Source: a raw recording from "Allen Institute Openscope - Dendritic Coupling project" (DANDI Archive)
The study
Awake head-fixed mice, free to run on a wheel, watched Gabor-patch sequences and natural movies, first habituated and later with violated patterns. The collection was made to ask whether coupling between apical dendrites and cell bodies depends on how well visual input matches predictions.

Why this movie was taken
It is one of many recordings, excerpted without regard to content. Male mouse 661749 (Cux2-CreERT2;Camk2a-tTA;Ai93, 93 days old), lateromedial visual area. Layer 2/3 pyramidal neurons express GCaMP6f, which brightens as calcium rises with activity. Two planes were imaged together by two-photon at 9.5 Hz. Left: nominal 21 µm, aimed at apical dendrites (may include upper somata). Right: nominal 175 µm, aimed at cell bodies. A bright cell can ghost at the same spot in the other panel. Blank screen 0 to 9.8 s; then regular 'rotate' Gabor sequences to 50.1 s (four 0.3 s images, then 0.3 s blank, every 1.5 s), no violations. Recorded running speed is 0 throughout. Motion-corrected and denoised by the authors; 3 raw frames averaged per frame (about 0.32 s), so fast events and individual image responses are blurred. Contrast is fixed but set separately per panel, gamma 0.7. Scale not recorded; the view may be rotated or mirrored.

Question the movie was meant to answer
Which structures in each plane change brightness, when, and is there any relation to the blank screen or the sequences, or between the two planes?

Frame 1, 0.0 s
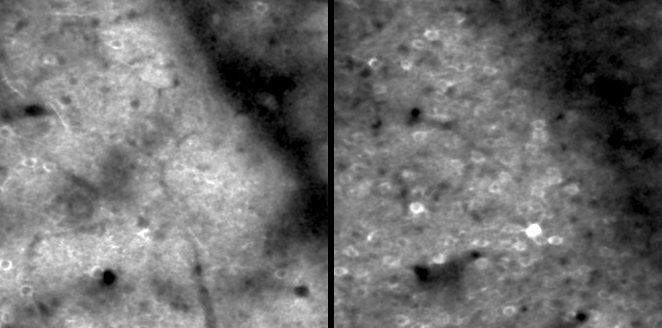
Layer 2/3 pyramidal neurons in higher visual cortex are being sampled at two depths while the mouse sits still before a blank screen. In the deeper plane, many cell bodies appear as rings because GCaMP6f fills the cytoplasm but is largely kept out of the nucleus. The shallow plane is mostly fine-grained neuropil, probably apical tufts mixed with labelled axons, with a few thin neurite segments and several ring-shaped somata, so it is not purely dendritic. Blood vessels contain no indicator and stay dark. The broad dark band in the shallow plane is probably a large surface vessel, and the dim tissue on the same side of the deeper plane fits its shadow.

In these cells, basal dendrites generally receive much of the local and feedforward input, while tufts collect feedback in layer 1. Spikes open calcium channels and can invade the dendrites, and tufts can also generate local calcium events. The experiment asks whether this coupling depends on prediction; here, only regular sequences will follow.

Most somata are dim, consistent with sparse firing. One deep soma is intensely bright with its nucleus obscured. It could be firing strongly, or have high resting calcium or heavy expression with a filled nucleus; only change over time can separate these.

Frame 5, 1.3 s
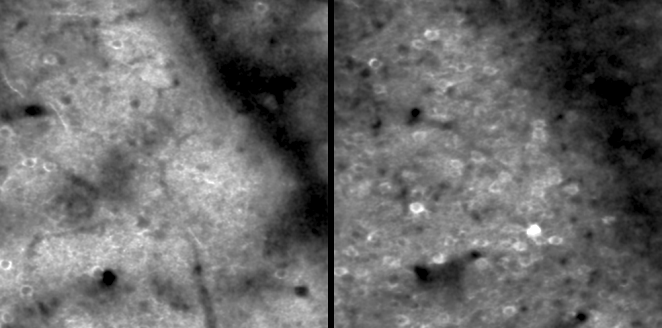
Individual cells and processes are changing calcium independently before any patterned stimulus, so this is spontaneous activity under the blank screen. In the shallow plane, a short branched neurite is brightest at the start, loses about half of its extra signal within 0.3 s and declines more slowly to 1.3 s. That fits the tail of a calcium transient, as calcium is pumped out and GCaMP6f releases it. Its onset preceded the recording, so a back-propagating spike, a local tuft event or an axonal signal cannot be told apart.

In the deeper plane, one soma in the upper group fades over a similar time, while another beside the vessel shadow brightens only by 1.3 s, probably a new burst of spikes. No matching soma lies directly below the neurite, but tufts can spread sideways, so this does not exclude a connection.

The diffuse neuropil also dims at 1.3 s, strongly in the shallow plane and less in the deeper one. This is probably a summed drop across many fine processes, so a shared background signal accompanies the separate bursts.

The brightest soma looks steady, but the display is saturated there, so a decaying burst and persistently high calcium cannot yet be separated.

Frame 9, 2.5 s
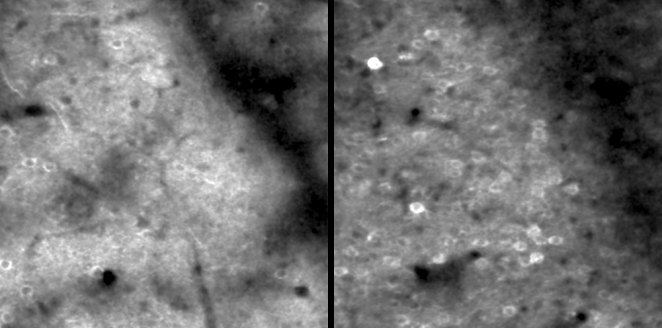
Activity is passing between individual deep-layer neurons while the screen is still blank, so these are spontaneous spikes rather than responses to the sequences. A soma at the edge of the upper group, a dim ring at 1.3 s, brightens by 1.6 s, looks filled by 1.9 s and is still bright at 2.5 s. A rise sustained this long suggests repeated spikes, with calcium entering faster than it is cleared.

Meanwhile the brightest soma comes out of display saturation by 1.6 s and fades until its ring reappears, so its steady start was the tail of a strong transient rather than permanent filling. A neighbour brightens at about 2.2 s, and a cell in the upper group at 2.5 s. The staggered timing argues against one shared drive to these cells. Another bright soma, with a clear nucleus, stays steady.

The neuropil tells a more collective story: it falls to a low at 1.6 s and recovers by 2.2-2.5 s across both planes, as several somata become active. It probably sums many axons and dendrites that single-cell bursts do not reveal, although crosstalk could add to the likeness between planes. Single shallow neurites show no clear transient of their own.

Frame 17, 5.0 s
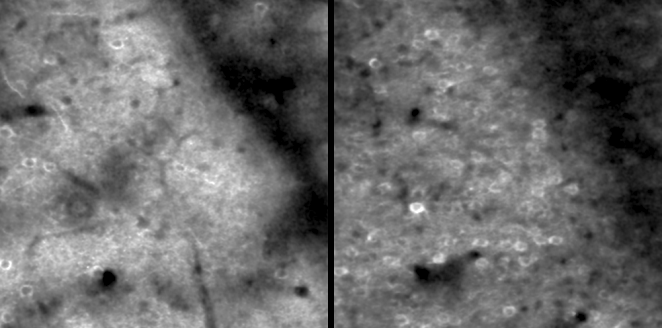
The deep-layer bursts are ending, and the active neurons are clearing their calcium while the screen is still blank. The soma that had filled by 1.9 s stays near its peak until 2.8 s, reopens into a bright ring by 3.5 s and then dims slowly to 5.0 s. This fits spiking that stops around 2.8 s, after which pumps and exchangers remove calcium and GCaMP6f releases it. Its flattened upper-group neighbour peaks later, at 3.2 s, and has lost most of its signal by 4.1 s. Two cells in the lower cluster have already faded substantially by 3.5 s. The different timing again suggests separate spike trains, although the diffuse neuropil of both planes crests at about 3.2 s and then sinks as the group quietens.

The clear-nucleus soma stays bright throughout, favouring strong expression or raised resting calcium over a burst.

One shallow neurite fires again. The short branched process that was bright at 0.0 s brightens at 4.1 s, peaks at 4.4 s at about the same strength and has nearly faded by 5.0 s. Its recurrence makes noise unlikely. No deep soma flashes with it, so a dendrite of an unseen cell, a local event and an axon all remain possible.

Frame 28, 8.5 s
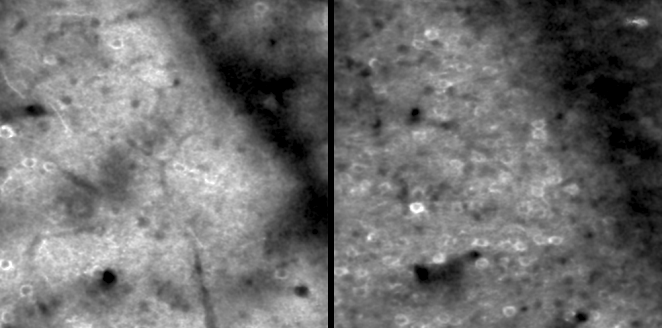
Separate neurons keep firing short bursts under the blank screen, and the shallow plane now shows calcium rising together in a soma and its attached process. A shallow soma at the tissue edge is already bright at 7.6 s and peaks at 7.9 s along with a thin process leaving it, probably a dendrite invaded by the cell's spikes. By 8.5 s the process has faded and the soma is returning to a ring. The lower end of a nearby neurite rises and falls over the same frames, which could mark another branch of that cell, but no link is visible. The deeper plane shows no matching flash there, which argues against ghosting.

In the deeper plane, the clear-nucleus soma fills at 5.4-5.7 s and reopens by 6.3 s. It therefore does fire, on top of a high baseline. A soma against the dark vessel brightens at 5.7-6.3 s and fades by 6.9 s; another in the lower cluster flares at 6.3-6.6 s. At 8.5 s an elongated profile lights up within the vessel shadow, with no shallow counterpart, and the shallow neuropil begins to brighten.

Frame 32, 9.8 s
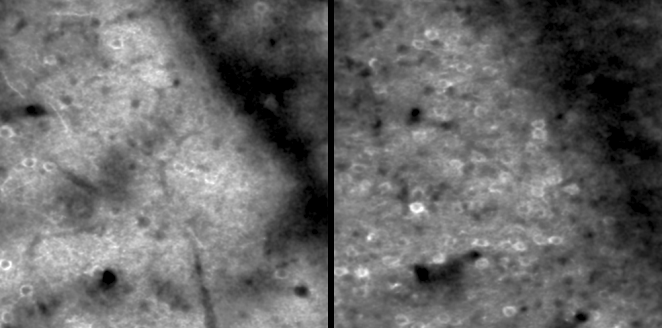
Layer 2/3 neurons keep firing brief bursts through the last of the blank screen, and at 8.8 s much of the tissue is briefly active together. The diffuse neuropil reaches its highest level of the blank period in both planes at 8.8 s, while several deep somata rise in that frame. Without a pattern on the screen, this is probably an internally generated surge of input or local activity.

In the deeper plane, the lower soma of a touching pair fills at 8.8 s and loses half of that signal by 9.1 s, while its partner hardly changes, so contact does not mean shared firing. The elongated profile in the vessel shadow fades by 9.1 s. A small profile below the lower vessel is bright at 9.1-9.5 s and dim by 9.8 s.

In the shallow plane, the edge soma continues clearing calcium. Two short neurite segments brighten at 8.8 s and soon fade, with no deep soma directly below flashing, so they may simply join the general rise.

A lower-cluster soma, at baseline at 9.5 s, brightens in the averaged frame that spans the first sequence onset. The timing suits a visual response, but one event cannot establish it.

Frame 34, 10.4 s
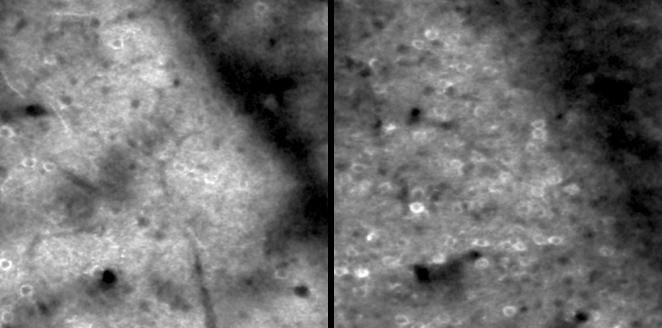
The first Gabor sequence has begun, and one deep-layer neuron appears to answer it at once. The lower-cluster soma that started to brighten at the onset fills completely at 10.1 s, probably from a short spike burst, and loses part of that signal by 10.4 s as calcium entry drops and clearance takes over. It showed no burst of this kind during the blank screen and was still at baseline at 9.5 s, so a response to the first image is the best reading. Recurrence at later sequence starts would test it.

A second soma, beside a small vessel in the upper part of the deep plane, brightens only at 10.4 s. Similar isolated bursts occurred on the blank screen, so its link to the images is uncertain.

The population as a whole does not switch on. The diffuse neuropil rises modestly in both planes between 9.8 and 10.4 s, but swings at least this large occurred before any pattern. Shallow somata and single neurites show no clear matching transient, so no dendritic partner of the responding cell is evident; its tuft may lie outside this plane, or carry signals too small to resolve.

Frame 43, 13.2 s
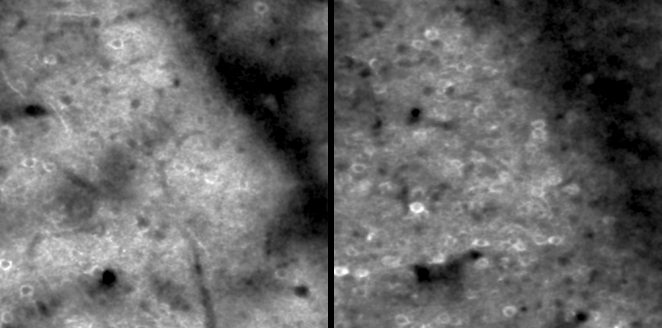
Three widely separated deep-layer neurons fire close together around the boundary between the first two sequences. A mid-field soma and one within the vessel shadow start to brighten at 11.0 s and peak at 11.3 s; a ring near the lower vessel joins at 11.3 s and peaks at 11.7 s. All have largely lost that signal by 12.0 s, consistent with brief spike bursts followed by calcium clearance. Their staggered starts, partly before the second sequence, make one shared image response unlikely.

Firing then moves on: a lower-cluster soma at the field edge is bright at 12.0 s and again at 12.6 s, a central soma flashes at 12.3 s, and another in the shadow peaks near 12.6 s. The upper cell that rose at 10.4 s shows no obvious repeat.

The lower-cluster soma that fired as the first sequence began is not clearly driven as the second begins at 11.3 s, but it rises again, weakly, at 12.9 s as the third begins. That is a second event at a sequence start, a hint of stimulus driving with unreliable or adapting responses.

A short streak near the lower shallow vessel flashes at 12.0 s for a single averaged frame, probably a brief neurite signal, with no match below.

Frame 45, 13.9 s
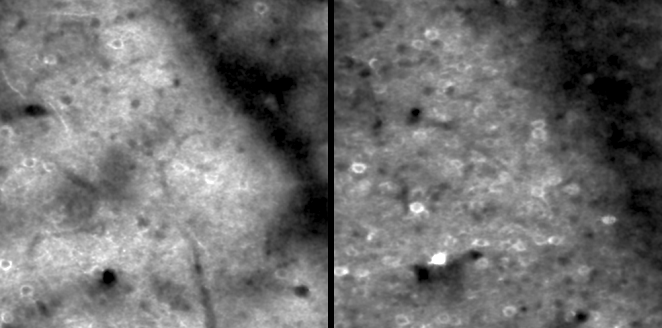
Deep-layer neurons continue to fire in sparse, staggered bursts during the third sequence. The strongest is a soma bordering the lower vessel: barely above the neuropil at 13.2 s, it is filled by 13.6 s and still saturated at 13.9 s, with a short spur at its edge that may be a proximal dendrite sharing the calcium rise. Such a fast, large rise suggests several closely spaced spikes, and the vessel beside it probably plays no part.

The lower-cluster soma at the field edge peaks at 13.6 s and loses most of that signal by 13.9 s. It had also brightened at 12.0 and 12.6 s, so it is firing repeatedly at intervals unlike the 1.5 s repeat, which suggests its own burst pattern rather than locking to the images. Two distant somata, one a ring with a clear nucleus and one at the shadow's margin, brighten only at 13.9 s.

The neuropil of both planes climbs from a low at 13.2 s to above average at 13.9 s, another collective swing alongside the separate bursts. Individual shallow neurites and somata show no clear matching transient, and the saturated deep soma leaves no visible ghost there.

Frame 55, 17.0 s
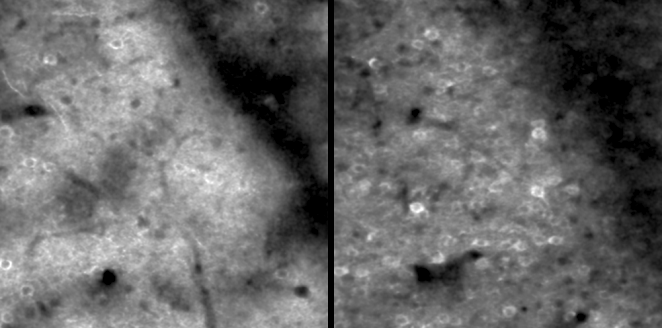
Four separated deep-layer neurons show raised calcium together at 16.4 s, about 0.6 s into the fifth sequence, as the neuropil of both planes also rises. A soma below a thin process and one across the field are at their peak then. The soma giving rise to that process, probably a dendrite, and the lower cell of the touching pair peak at 16.7 s and are still elevated at 17.0 s, suggesting more spikes or slower clearance; the pair's upper cell again changes little. Shared visual drive is plausible, yet no matching group appears at that phase of the fourth sequence, and the soma below the process also brightened at 14.2-14.5 s, not one 1.5 s cycle earlier.

The neuron that fired at the first sequence start rises again at 16.1 s, just after the fifth begins, but weakly. Its third event at a sequence start strengthens the case that this one cell is driven by the onset.

Earlier, the vessel-side soma had cleared most of its calcium by 14.5 s, the lower field-edge soma flares at 14.8 s, and an upper soma fills at 15.4-15.8 s.

In the shallow plane, one upper soma brightens from 16.4 s to a peak at 16.7 s, but neurites show no clear matching response.

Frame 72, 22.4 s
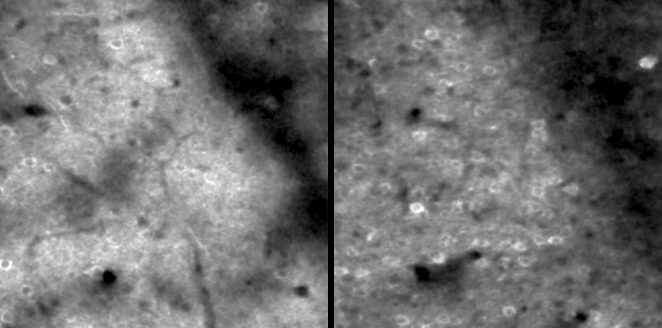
Most deep-layer neurons have returned to low calcium, leaving a quieter stretch while the sequences continue. The lower cell of the touching pair and the soma with the process lose most of their extra signal by 18.0 s; the process stays faintly visible to 18.9 s before blending into the neuropil. The neuropil of both planes sinks to a trough near 17.5 s, so the lull is shared by fine processes as well as somata.

One cell breaks the quiet in step with the stimulus. The lower-cluster soma that fired at the first sequence start brightens at 18.9 s and again at 22.1 s, each within about 0.3 s of a new sequence beginning, yet is silent at the starts between. Repeated events at this phase favour drive by the first image, transmitted on only some repeats. The 16.4 s group, by contrast, does not reappear at its phase at 18.0, 19.5 or 22.4 s.

A different neuron, deep in the vessel shadow, rises at 22.1 s and is intensely filled at 22.4 s, probably from a burst of spikes. It leaves no evident shallow ghost. The shallow upper soma dims by 18.0 s, and no single neurite can be linked to these cells.

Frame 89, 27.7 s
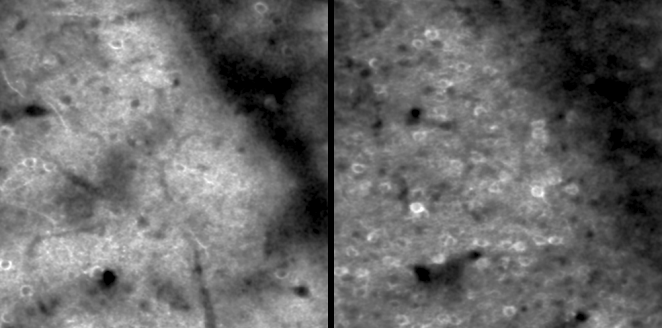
After a quiet stretch, cells in both planes become active over about 1 s. In the shallow plane, a round soma rises at 24.6 s, flashes at 24.9 s and fades quickly. Almost directly beneath it, a deep soma is a faint ring at 25.2 s, bright at 25.5 s and saturated through 26.2 s, probably from a strong burst of spikes. The 0.6 s delay rules out a simple ghost and suggests two cells firing in succession.

Smaller deep rises join at 25.5-25.8 s: a patch near the lower vessel, a lower-cluster soma and cells near the far edges. The neuropil climbs with them, reaching one of its highest levels in the deeper plane at 25.8 s and staying high in the shallow one. So fine processes are collectively active even though no single shallow neurite flashes. By 26.8 s the strongest soma is a partial ring, as clearance takes over.

The group starts about 0.7 s into a sequence but is not active at that phase one cycle earlier, so shared internal input remains as plausible as image drive. The cell that has fired at several sequence starts is silent here. Firing then moves on: one soma intensifies by 26.8 s and another, across the field, by 27.4 s.

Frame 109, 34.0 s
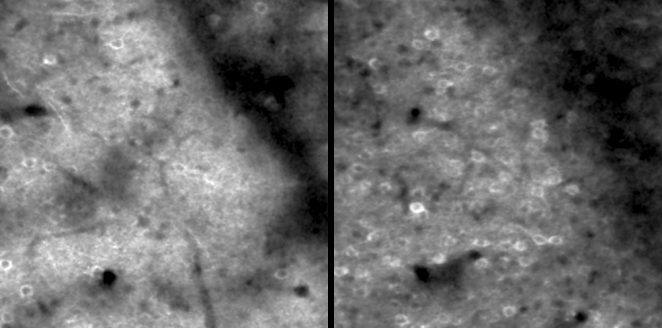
Shallow neurites now show their clearest transient of the sequence period. A long, thin process near the tissue edge, faint at 28.7 s, is bright along its visible length at 29.9-30.3 s and back near the neuropil by 30.9 s. That spread fits a back-propagating spike, a regenerative dendritic event or an axonal signal. No deep soma visibly flashes with it, so its parent is unidentified and coupling cannot be judged. The surrounding neuropil is falling at the time, reaching one of its deepest troughs in both planes at 30.6-30.9 s, so this is an event of its own rather than part of a general rise.

A shallow soma behaves differently: part of it brightens by 33.1 s and stays bright at 34.0 s, suggesting continued spiking or slow clearance. The deeper plane shows no matching change there, arguing against ghosting.

Among deep neurons, the lower-cluster cell that tends to fire at sequence starts does so again at 28.1 s, just after one begins. Another within the vessel shadow is filled at 28.7-29.0 s and dim by 29.9 s. By 33.1-34.0 s, a thin process meeting a lower soma stands out, probably a dendrite. Apart from the onset cell, these events show no clear sequence locking.

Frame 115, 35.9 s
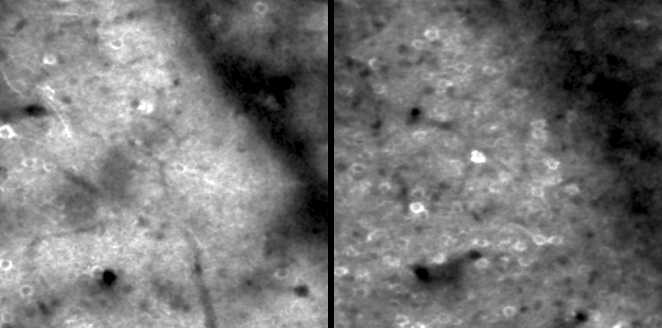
Deep-layer firing passes from cell to cell, and shallow activity becomes unusually widespread. The lower soma with the thin process saturates at 34.7-35.0 s and then declines, probably after a short spike burst. A shallow neurite almost above it begins to rise only at 35.0 s and peaks at 35.3 s. That lag is long for a single back-propagating spike, though a dendrite might respond late in a burst. Another neurite and a separate patch, both away from this soma, brighten over the same frames, so shared timing alone does not show coupling.

The partly bright shallow soma fills at 35.3-35.6 s and fades by 35.9 s, as a deep profile in the vessel shadow comes and goes.

At 35.9 s a central deep soma saturates while a neighbour rises. In the shallow plane the edge soma and its process brighten again, and so does the lower end of the nearby neurite, as at 7.9 s. This repeat supports a link, although the neurite end also rose without the soma at 35.0 s. The round soma that flashed at 24.9 s begins a new rise. The neuropil surges in both planes too. Nothing similar occurred one cycle earlier, so shared internal input is as plausible as image drive.

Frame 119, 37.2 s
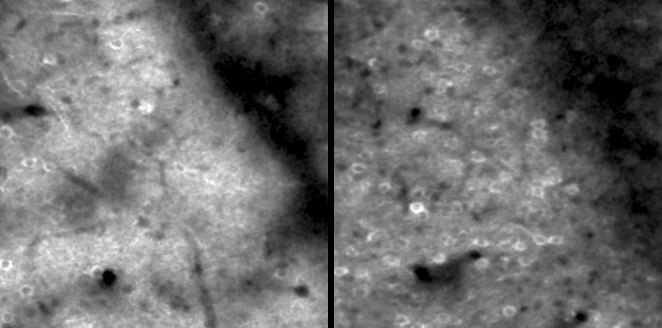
The activity seen at 35.9 s breaks up into separate time courses. The round shallow soma is saturated at 36.3-36.9 s and falls by 37.2 s, a longer burst than its flash at 24.9 s. It is displaced from the central deep soma, which dims by 36.3 s and is a ring by 36.6 s, and nothing flashes at the deep spot beneath it, so this is a shallow cell firing its own burst rather than tuft or ghost.

The shallow edge soma is a dim ring again by 36.3 s, but an upper neurite segment nearby peaks only then, stays bright to 36.6 s and fades later. Its different time course weakens the case that it belongs to that soma, though dendritic calcium can outlast somatic calcium.

Around the blank ending this sequence, new deep cells rise at 36.6 s: a ring, a small profile near the opposite field edge from the shadow, and a cell bordering the shadow. Another profile follows at 36.9 s. All have largely faded by 37.2 s, consistent with brief, staggered spiking.

The neuropil of both planes stays near its highest level until 36.6 s and then drops by 37.2 s, so a collective surge lasting about 1 s underlies these separate bursts.

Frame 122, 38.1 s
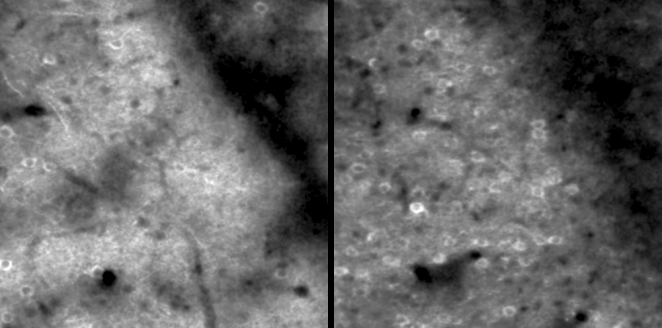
Calcium signals become brief and scattered again as the surge subsides. The shallow soma that was saturated at 36.3-36.9 s has lost more than half of that signal by 37.5 s. Almost directly beneath it, a deep soma starts to brighten at 37.5 s, is brightest at 37.8 s and is dim again by 38.1 s, probably a short spike burst. The same order occurred at 24.9-25.5 s: shallow first, deep about 0.6 s later. The delay rules out simple ghosting and simultaneous invasion of one cell by its spikes; these look like two neurons recruited in succession, though two cases could be chance.

At 37.5 s, a small irregular patch beside the round shallow vessel also flashes and mostly fades by 37.8 s, at the spot that flickered at 12.0 s. It could be tuft branches or the cap of a soma; nothing brightens below it. A deep profile near the far edge rises in the same frame, but is too distant to link.

The shallow-and-deep pattern of 35.9 s does not return one cycle later, at about 37.5 s, which weakens the case for reliable sequence drive. The neuropil of both planes falls below its average by 38.1 s, so the whole tissue is quietening.

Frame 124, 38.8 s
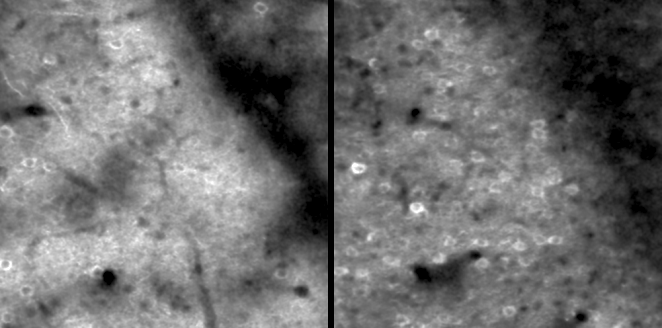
As a new sequence starts, two deep-layer neurons fire in turn. The lower-cluster cell that prefers sequence starts makes a small rise at 38.5 s, about 0.2 s after onset. Its responses are much weaker than at the first sequence and occur at only some starts, which suggests adaptation or variable drive.

A ring-shaped soma near the field edge, still dim at 38.5 s, is near-saturated by 38.8 s, a rise within a single averaged frame that probably reflects a short burst of spikes opening calcium channels. The centre is less bright than the rim, as expected when indicator is largely kept out of the nucleus. This cell is a repeat burster, having also fired at 13.9, 26.8-27.4 and 36.6 s, and those events fall at different sequence phases, so reliable image locking is not evident for it.

The neuropil of both planes rises clearly between 38.5 and 38.8 s, so fine processes take part even though individual shallow neurites do not stand out. The touching pair of shallow somata almost directly above does not flash, which argues against ghosting. No dendritic partner is visible; the tuft may lie elsewhere. The persistently bright clear-nucleus soma is unchanged.

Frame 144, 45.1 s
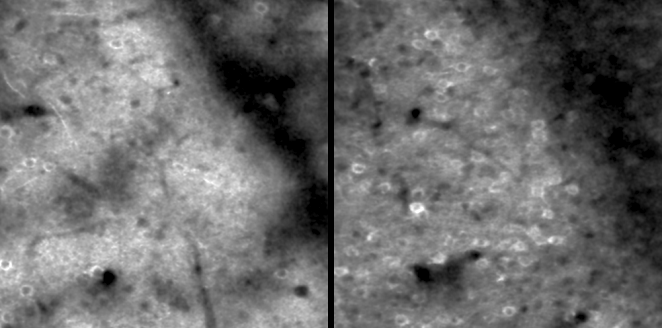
Layer 2/3 firing stays sparse, and the neuron that saturated at 38.8 s keeps bursting on its own schedule. It is a dim ring by 39.7 s, as clearance takes over, rises moderately at 43.5 s, peaks again at 44.8 s and is already declining at 45.1 s. It is low at 41.9 s, close to the sequence phase of its 38.8 s burst, so reliable image-locked drive looks unlikely.

Another deep soma, at the upper field edge, is bright from 40.7 s, peaks at 41.3 s and is gone by 41.9 s; the mid-field soma of the 11.3 s group fires again at 41.0-41.3 s. At 44.8 s the soma that was saturated at the start of the recording flares and fades by 45.1 s. Cells are thus reused at long, irregular intervals.

In the shallow plane, an irregular patch on the rim of the round vessel brightens sharply at 43.2-43.5 s, a soma cap or branch cluster with no match below. A thin oblique process near the touching pair lies almost above the bursting neuron, but its signal does not measurably change with that cell at 38.8, 43.5 or 44.8-45.1 s. It may be unrelated, or somatic spikes may fail to reach it detectably.

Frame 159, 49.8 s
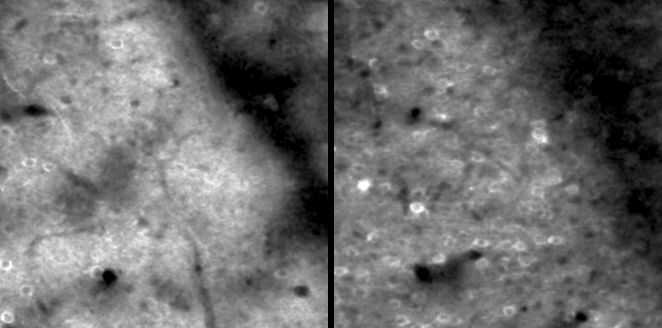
Layer 2/3 firing falls quiet and then resumes in several cells as the sequence block nears its end. The neuron that burst at 44.8 s no longer stands out by 46.0 s, while the thin shallow process almost above it keeps its steady, faint signal, so nothing here supports coupling between them. Two small deep profiles fire at 45.4 and 45.7 s.

The deep upper-middle soma, which fired at 25.5-26.2 and 37.8 s, brightens at 48.2 s and is back near the neuropil by 49.2 s. This time the shallow soma above it did not flash first, so the earlier shallow-then-deep order is not obligatory.

At 49.8 s, in the second half of a sequence, several cells rise together: a saturated soma close to the 38.8 s neuron, which had also joined the 16.4 s group, a bright profile at the lower edge of the deep touching pair, and a few weaker ones. The profile is displaced from the centre that filled at 8.8 and 16.7 s, so it may be another cell overlapping the pair. No such group appears close to the same phase at 46.7 or 48.2 s.

The shallow neuropil rises, and a shallow edge soma brightens with no deep match below, arguing against ghosting.

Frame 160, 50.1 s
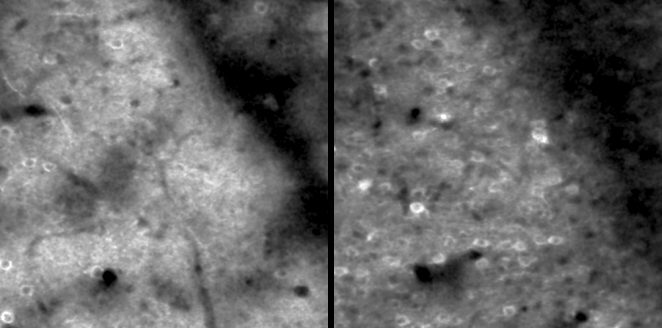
The cells that rose at 49.8 s are already separating, so even this loose group did not share one spike train. The saturated deep soma loses part of its signal within one averaged frame, probably because its burst has stopped. A small soma by the upper vessel brightens further, and the profile at the lower edge of the touching pair stays high. The clear-nucleus soma is unchanged.

The neuropil dims across both planes in the same step. Over the recording these diffuse swings follow each other closely between planes and are just as large on the blank screen, so they are mainly spontaneous, although crosstalk may inflate the match. During sequences the shallow neuropil adds a small rhythm, highest about 0.6-0.9 s after each start and lowest around the blank. Dark vessels share little of it, so leaked screen light is unlikely. In primary visual cortex too, neuropil is spatially coherent and responds more reliably than neighbouring somata (PMC5519560).

Deep bursts occur at the same overall rate on the blank screen and during sequences. Only the lower-cluster onset cell shows convincing 1.5 s locking, on some repeats and fading with time. Soma-dendrite coupling across planes remains unproven.

